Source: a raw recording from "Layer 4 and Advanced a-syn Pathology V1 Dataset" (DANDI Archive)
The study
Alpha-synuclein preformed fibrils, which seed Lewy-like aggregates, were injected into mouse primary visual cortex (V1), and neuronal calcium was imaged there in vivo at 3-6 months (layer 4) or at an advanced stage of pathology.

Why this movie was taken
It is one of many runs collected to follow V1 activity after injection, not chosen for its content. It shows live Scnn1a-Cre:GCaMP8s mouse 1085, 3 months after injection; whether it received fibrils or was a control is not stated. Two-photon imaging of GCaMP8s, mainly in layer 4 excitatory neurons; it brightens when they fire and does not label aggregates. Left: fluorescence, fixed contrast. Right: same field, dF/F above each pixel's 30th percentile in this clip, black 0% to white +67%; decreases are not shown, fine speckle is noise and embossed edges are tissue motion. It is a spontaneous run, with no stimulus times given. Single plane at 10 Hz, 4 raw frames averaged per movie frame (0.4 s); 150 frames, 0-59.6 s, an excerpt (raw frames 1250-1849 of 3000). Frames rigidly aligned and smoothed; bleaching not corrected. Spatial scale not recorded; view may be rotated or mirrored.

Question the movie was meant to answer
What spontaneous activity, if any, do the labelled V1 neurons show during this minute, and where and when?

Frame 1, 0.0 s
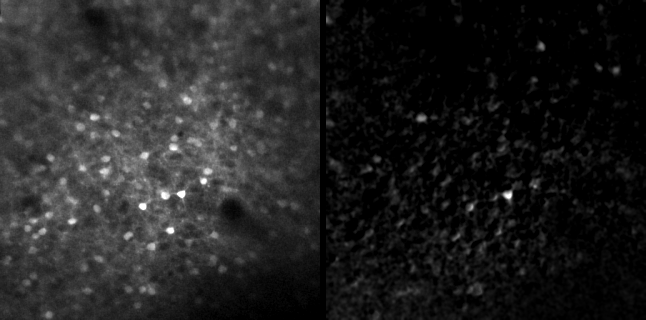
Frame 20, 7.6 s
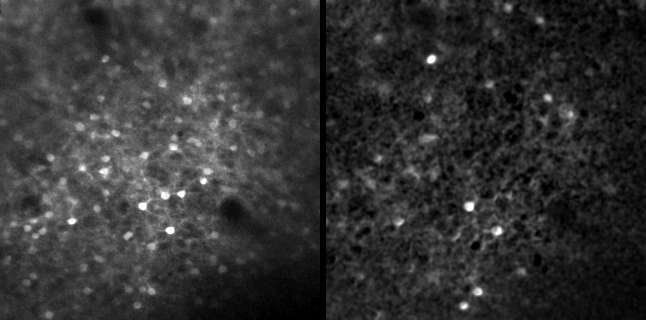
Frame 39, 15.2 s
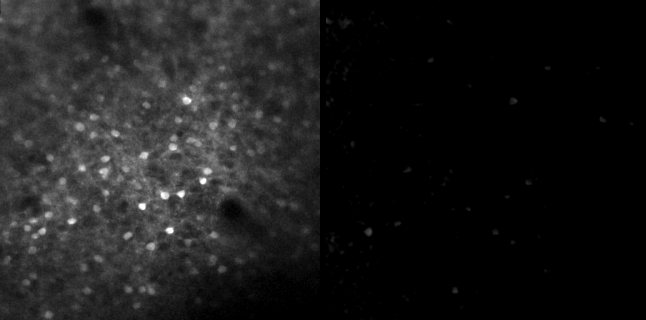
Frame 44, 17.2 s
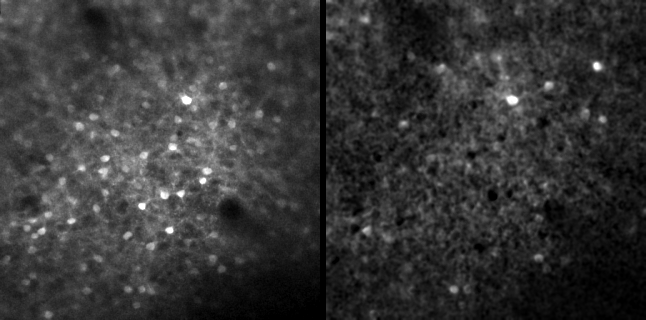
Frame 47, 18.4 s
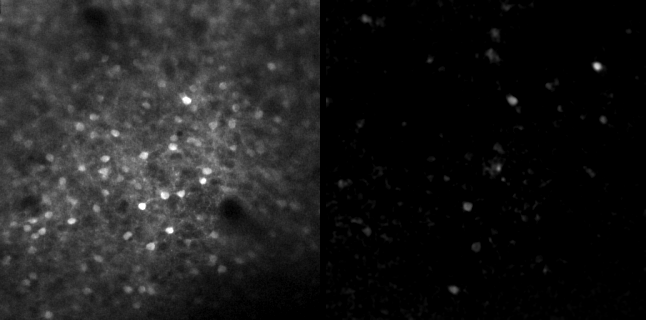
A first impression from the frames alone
One central neuron bursts repeatedly with its dendrites and is probably also the cell active in the first frame. Seen: the neuron that fills soma and dendrites at 22.8, 36.8, 46.0 and 48.0 s lies at the same place as the cell active at 0.0 s. It also shows soma-only rises near 26.8, 34.0, 40.8-44.0 and 52.0-52.4 s, yet is dark at 20.4 s while neuropil is high. The notes treat the 0.0 s cell separately. It is therefore among the most repeatedly active cells and seems to have two modes: soma plus dendrites, or soma alone. Inference: these may be high-frequency bursts with back-propagation or dendritic spikes versus a few single spikes. Alternatively, very bright expression may simply make its dendrites visible only in its largest events. Fibril-related hyperexcitability is speculative because treatment is unknown.

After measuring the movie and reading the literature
One busy neuron's dendrites brighten with its soma
In one minute, one very active visual-cortex neuron brightened 28 times, including in the first frame, and in 21 of those 28 events its nearby branches clearly brightened too, with no detectable split into two kinds of event.

What could not be tested comes first. Only 0.4 s averages of 600 of 3000 raw frames were available, with no spike recording and no treatment label. Bursts, back-propagation, dendritic spikes and fibril effects are therefore untested. The two-mode test had only 54-64% power.

The finding concerns one neuron, beside the large vessel in V1, said to fire repeatedly, sometimes with its dendrites and sometimes with its soma alone, and to be the cell bright in the first frame.

The identity claim holds: the same triangular soma and processes appear in frames 1, 58, 93, 116 and 121, with local shifts of at most 0.7 px. The cell is first of 75 detected somata by event count, second by time active and seventh by peak.

The soma-only class does not hold up. In 11 of 12 frames tested as soma-only, dendrite exceeds its quiet mean by more than 1 SD, and in 6 of 12 by 2 SD, against 6 of 43 and 1 of 43 quiet frames. Over 28 somatic peaks, dendrite exceeds 2 SD in 21 and 1 SD in 26; the two failures are small events. Dendritic signal rises with soma signal across bins, and the correlation of 0.73 survives neuropil and motion removal (0.71) and low-motion selection (0.70), against at most 0.17 in shifted controls. Branch pixels rise 28-46 units while radius-matched off-branch pixels rise 12-18, about the neuropil change, so part but not all of the rise is background.

Evidence against simple scaling remains. Bent and linear-plus-step fits beat a straight line. Seven of 28 peaks stay below 2 SD. Frame 60 has a strong soma (52%) with almost no dendrite signal, and frame 1 is soma-heavy. Dendrite is relatively lower when the soma falls, so frame 60, late in the 22.8 s event, may be a tail; this is inference, fitting the slower somatic decay in PMC6664352.

Display could have helped create the appearance: contrast caps at 67% and zero hide weak branches and flatten strong somata, and averaging merges fast events. It could produce the bend and a soma-only look. It is unlikely to produce branch-shaped signal locked to the soma.

Branches are clear by eye in 1 of 5 other movies; three chosen cells, two there and one here, also show dendrite rising with soma. The nearest paper, PMC6974354, reports small somatic events fading along V1 layer 5 dendrites. What is left is one presumed layer 4 example of known soma-dendrite coupling, graded rather than shown to be two modes (0.78).

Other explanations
1. Two modes (burst or dendritic spike versus few spikes). For: bent and linear-plus-step fits beat a straight line; ratios scatter; frame 60. Against: 11 of 12 claimed soma-only frames have dendrite >1 SD; no second component. Probability 0.13; not excluded, power 54-64%.
2. Motion or focus. For: embossing in frames 1, 116, 121. Against: r = 0.70 in 95 low-motion frames; frames 58 and 93 shift <=0.2 px. 0.03.
3. Blur from the soma, neuropil or neighbour. For: off-branch pixels also rise 12-18 units (about the neuropil change); wedge correlations are negative at 30, 75 and 150 degrees, where flanks overlap branches, and the left branch points at a neighbour. Against: branches rise 28-46 units; lower branch r = 0.69; r = 0.71 after neuropil and motion removal. 0.05 as main cause; it contributes some of the signal.
4. Frame-1 cell is another neuron: footprint says no. 0.01.
5. Fibril-related hyperexcitability: untestable, treatment not stated; one cell must rank first.

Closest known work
NEAREST: PMC6974354 (opened, passages): mouse V1 layer 5, GCaMP6s; soma and dendrite strongly coupled, about 40% of somatic events attenuate towards the tuft, mostly small ones. Same: small somatic events can look soma-only. Differs: layer 5, apical trunk and tuft. Left as new: only one presumed layer 4 cell with proximal branches, not a new principle.
PMC6664352 (opened, passages): review; proximal dendritic calcium scales linearly with spike number in layer 2/3 in vivo; somatic decay expected slower than proximal dendrite. Differs: patched cells, synthetic dye.
PMC6821494 (opened, passages): motor cortex; most dendritic transients coincide with global events. Differs: area, layers, task.
PMC5504123 (opened, passages): layer 5 basal dendrites, calcium from evoked spike patterns; a high-frequency component can boost it in thick-tufted cells. Differs: cell type, evoked.
PMC8643497 (opened, passages): raised spontaneous activity in layer 2/3 somatosensory cortex 9 months after striatal fibrils. Controlled population; not comparable to one cell of unknown treatment.

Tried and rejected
Two-component mixtures on residuals, ratio, amplitude and single branches: none preferred, but power 54-64%. Pure step is worse than a line (BIC 584 vs 571), linear-plus-step is better (563), bent line best (558). First registration script failed, replaced in a check. Automated wedge counts across movies rejected. The wedge test is not a clean control: several off-branch angles are negative (-0.4 to -0.5), so a radius-matched test was added. Left panel saturates over the soma, so rim pixels and the right panel were used. Among the top 20 wedges per movie some other cells did prefer two components, by up to 92 BIC units; these wedges are contaminated by neighbours and were not pursued.

